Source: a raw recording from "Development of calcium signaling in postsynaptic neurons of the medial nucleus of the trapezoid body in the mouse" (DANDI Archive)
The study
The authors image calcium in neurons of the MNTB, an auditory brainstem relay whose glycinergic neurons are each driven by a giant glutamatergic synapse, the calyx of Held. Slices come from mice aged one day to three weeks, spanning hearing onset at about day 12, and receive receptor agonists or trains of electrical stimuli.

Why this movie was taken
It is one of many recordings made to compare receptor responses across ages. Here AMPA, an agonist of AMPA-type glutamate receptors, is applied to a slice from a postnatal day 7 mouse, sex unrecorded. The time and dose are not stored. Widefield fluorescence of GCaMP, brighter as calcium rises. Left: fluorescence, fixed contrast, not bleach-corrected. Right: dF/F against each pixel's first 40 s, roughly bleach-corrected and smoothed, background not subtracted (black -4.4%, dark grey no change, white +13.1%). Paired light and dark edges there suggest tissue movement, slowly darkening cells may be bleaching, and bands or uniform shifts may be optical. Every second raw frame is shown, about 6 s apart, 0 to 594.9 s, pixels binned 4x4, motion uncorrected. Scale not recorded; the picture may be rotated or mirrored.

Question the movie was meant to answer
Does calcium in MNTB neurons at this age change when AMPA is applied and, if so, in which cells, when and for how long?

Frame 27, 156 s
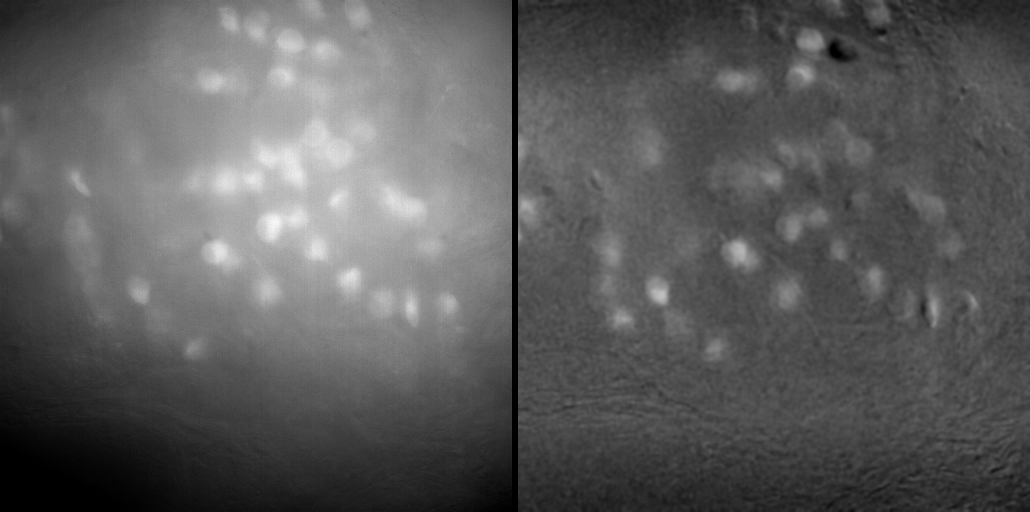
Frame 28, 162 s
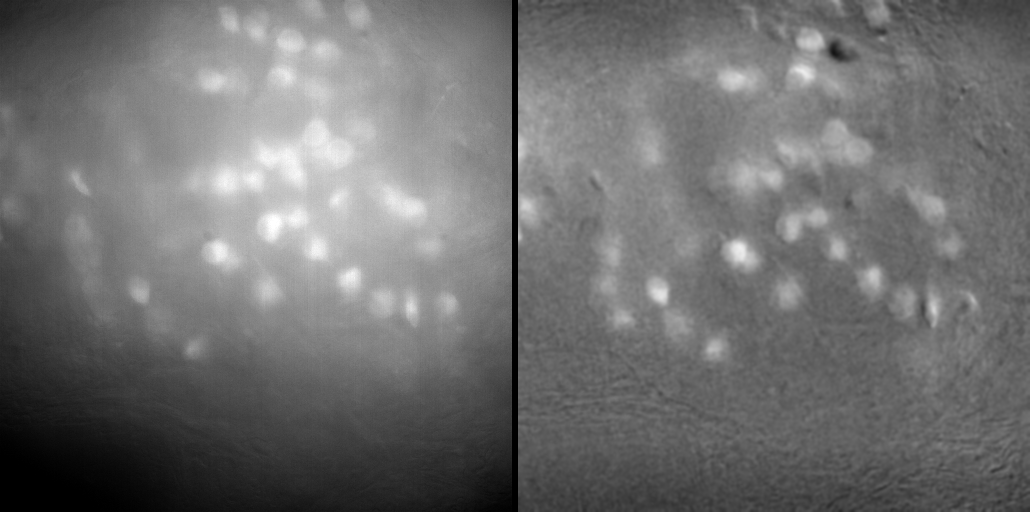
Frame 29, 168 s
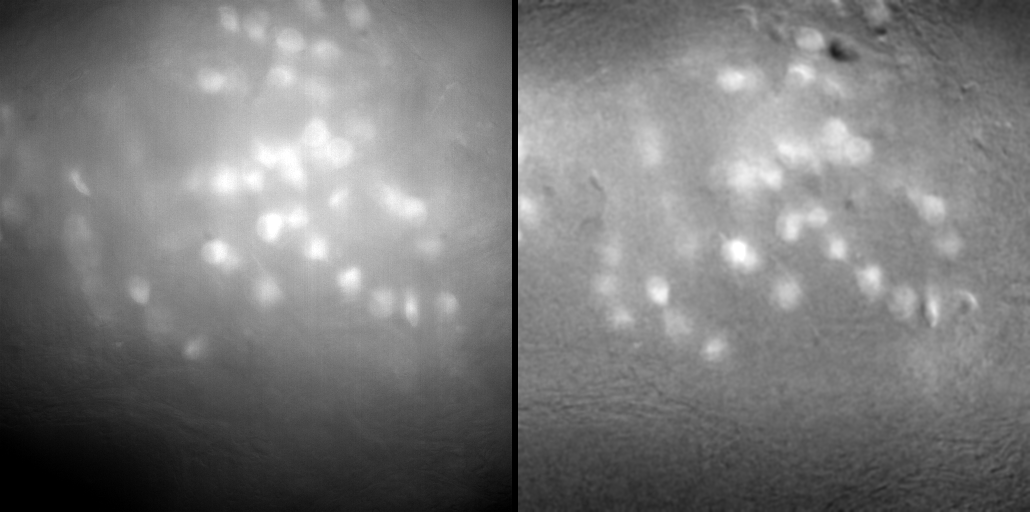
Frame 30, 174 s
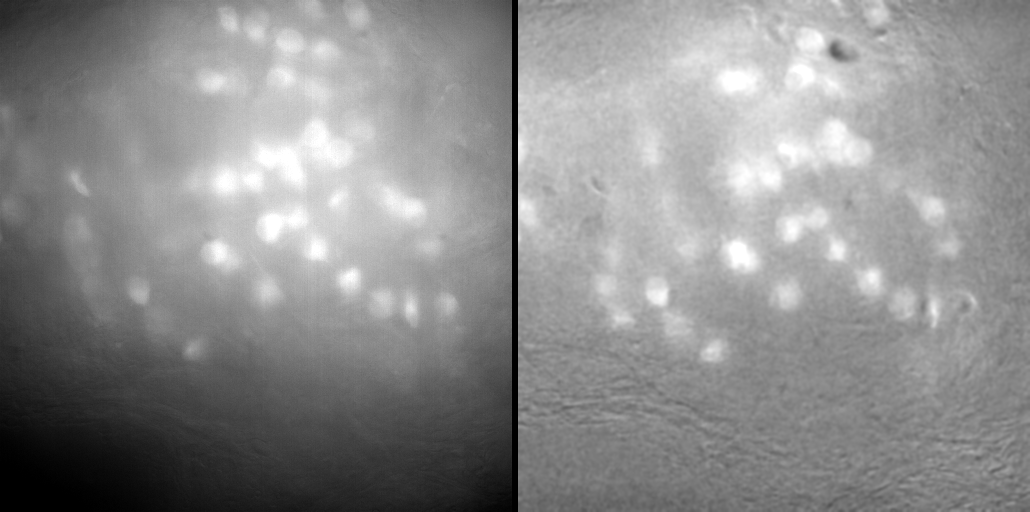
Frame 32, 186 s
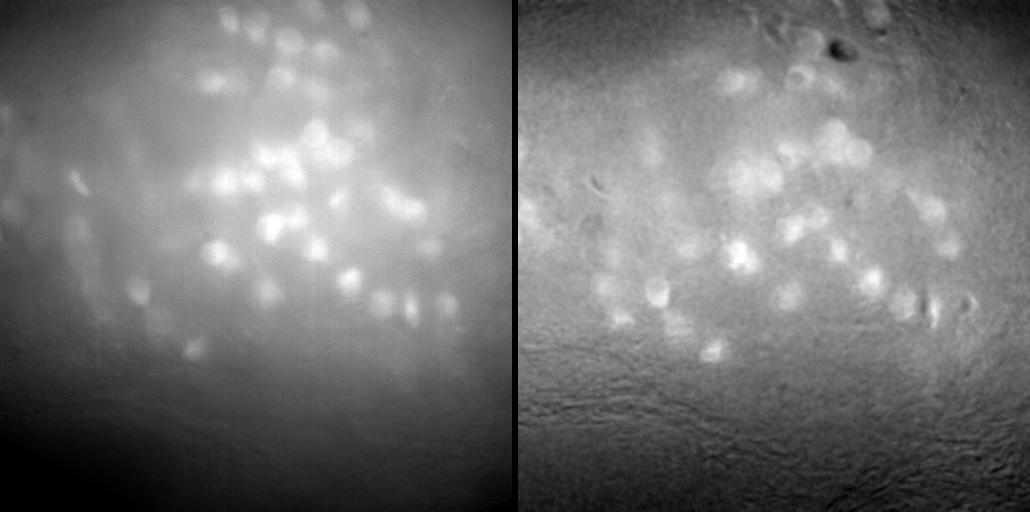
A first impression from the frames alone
Somata enlarge while the calcium signal falls and do not shrink back. Frames: whole-soma brightening at 156-174 s turns into nearly complete rims around dimmer centres from 180-222 s. The earlier notes put raw outlines about 14% larger in area by 222 s and about 32% by 318 s, with edges nearly as sharp and no shrinkage later. Established: glutamate-receptor activation can load neurons with ions and water. Inference: AMPA probably leaves many immature principal neurons swollen for minutes after calcium has mostly declined, so volume recovery outlasts the calcium episode. An axial shift could widen some outlines, and dilution of GCaMP by swelling would bias the calcium decay.

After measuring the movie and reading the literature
Cell bodies look bigger after AMPA calcium response
In one slice from a week-old mouse, most of the measured auditory brainstem neurons looked wider (typically 10-18% more area) as an AMPA-triggered calcium signal faded, which could be mild swelling but cannot be cleanly separated from a shift of the slice through focus.

No available test can show that soma volume rose: there is no z-stack, calcium-insensitive channel or vehicle movie, and one expected sign of swelling, more growth in stronger responders, was absent.

What is seen is narrower. In this P7 slice, somata brighten at about 156-174 s. As they dim, about 25 of 42 tracked outlines become >10% larger by 228 s. Median area is flat for 120 s, then 1.04, 1.09, 1.14, 1.14 and 1.18 between 156 and 300 s, with median edge width unchanged. Separate windows gave 1.10 about 100 s after onset, mostly gained after the calcium peak; of 27 stable-edge cells about 18 grew and 4 shrank. The reader's sequence and 14% figure hold; 32% is about double the median.

Timing favours some swelling. Two isolated cells that barely changed before the drug grew about 30% per minute afterwards at constant fitted blur. Blur and tissue stretch are too small to explain the early medians, though outline steps are about 5% in area. The same animal's steadier NMDA movie shows 4-8% growth after its response. Two P7 AMPA-labelled movies with little MNTB response stay near 1.00. But the NMDA movie does not differ from one of these (p=0.29), and that control was steadier than main after the response. All positive cases come from one animal.

Focus is the equal rival. Background texture changes faster once the cells respond; structures enter and leave; cell f plainly came into focus. Weak responders grew most, cells with broadening edges grew more than the rest, and pre-drug growth weakly predicted later growth. In another movie, size fell as contrast rose. Widefield projection cannot separate a larger soma from a different depth. After about 320 s edges blur and the plane has changed, so persistence is not established.

I put early swelling at about 50% and axial shift alone at 40%. Cause and persistence are untested. Integrated fluorescence was 1.12 when contrast was 1.04, so any bias in the calcium decay is small.

The source paper measured ROI intensity; the parts read report nothing on soma size. Agonist-induced neuronal swelling in slices is known for NMDA and domoic acid (PMC8536653). At best this is a new site for a known effect. Imaging the tdTomato that these mice carry, ideally in depth, would decide it.

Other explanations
1. Axial shift alone, bringing a wider section of each soma into view (about 40%). For: faster texture loss at the response, entering and leaving structures, cell f sharpening, pre-drug growth predicting later growth, weak responders growing most. Against: cells b and p; no growth in rec_16244256 at similar texture loss. Probably dominant after about 320 s.
2. Defocus blur (about 5% as main cause early; some part in the 13 edge-broadened cells). Against: median edge width 0.97-1.00 to 300 s.
3. Rim-versus-centre calcium or contrast change biasing the outline (about 5% as main cause). For: negative contrast-size relation in rec_16244256. Against as sole cause: cell b's outer border moves outward.
4. Whole-slice stretch: too small and too steady (3.4% areal at the end).
5. Processing: the 4x4 binning, every-second-frame sampling and my 5-frame averages limit precision but would not create a step at the response. Widefield projection is the real weakness: it cannot tell a larger soma from a different depth. The right panel's fixed baseline and bleaching correction can turn any spread, blur or shift into rims, so rims are not evidence; areas were measured on the left panel.

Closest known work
Nearest opened: PMC8536653 (passages), a review stating that glutamate agonists such as NMDA or domoic acid swell neurons in brain slices without spreading depolarisation, that a chloride-channel blocker reduces NMDA swelling, and that ouabain-evoked soma swelling did not recover. Same: agonist, slice, enlarged neurons. Differs: two-photon with fluorescent neurons, other regions, no AMPA example in the passages read. Left as new, if real: only the cell type (immature MNTB neurons), AMPA, and the overlap with a GCaMP decay.
PMC13679670 (opened in part): source study, intensity only.
PMC4916329 (opened): repetitive firing swells cortical axons, not dendrites.
PMC3758302 (not opened; openings): swelling and blebbing of cortical neurons under excitotoxic agonists.
PMC10471688, PMC11423184 (not opened; openings): chloride-dependent neuronal swelling in hypoxia or stroke.
One MNTB search returned nothing on agonist-induced swelling.

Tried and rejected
First soma coordinates were misread from the resized sheet and corrected. Disc fits were unstable for crowded cells (o, h2, c, j, i, late n), so population claims rest on half-maximum outlines. A local jump in the bottom strip suggested sudden tissue expansion; the whole-field strain was steady. The expected link between response size and growth was not found. Areas after about 320 s were not used as evidence of swelling. P14/P21 movies were viewed but not scored. The NMDA movie was first taken as firmer support; its difference from one control is not significant (p=0.29).

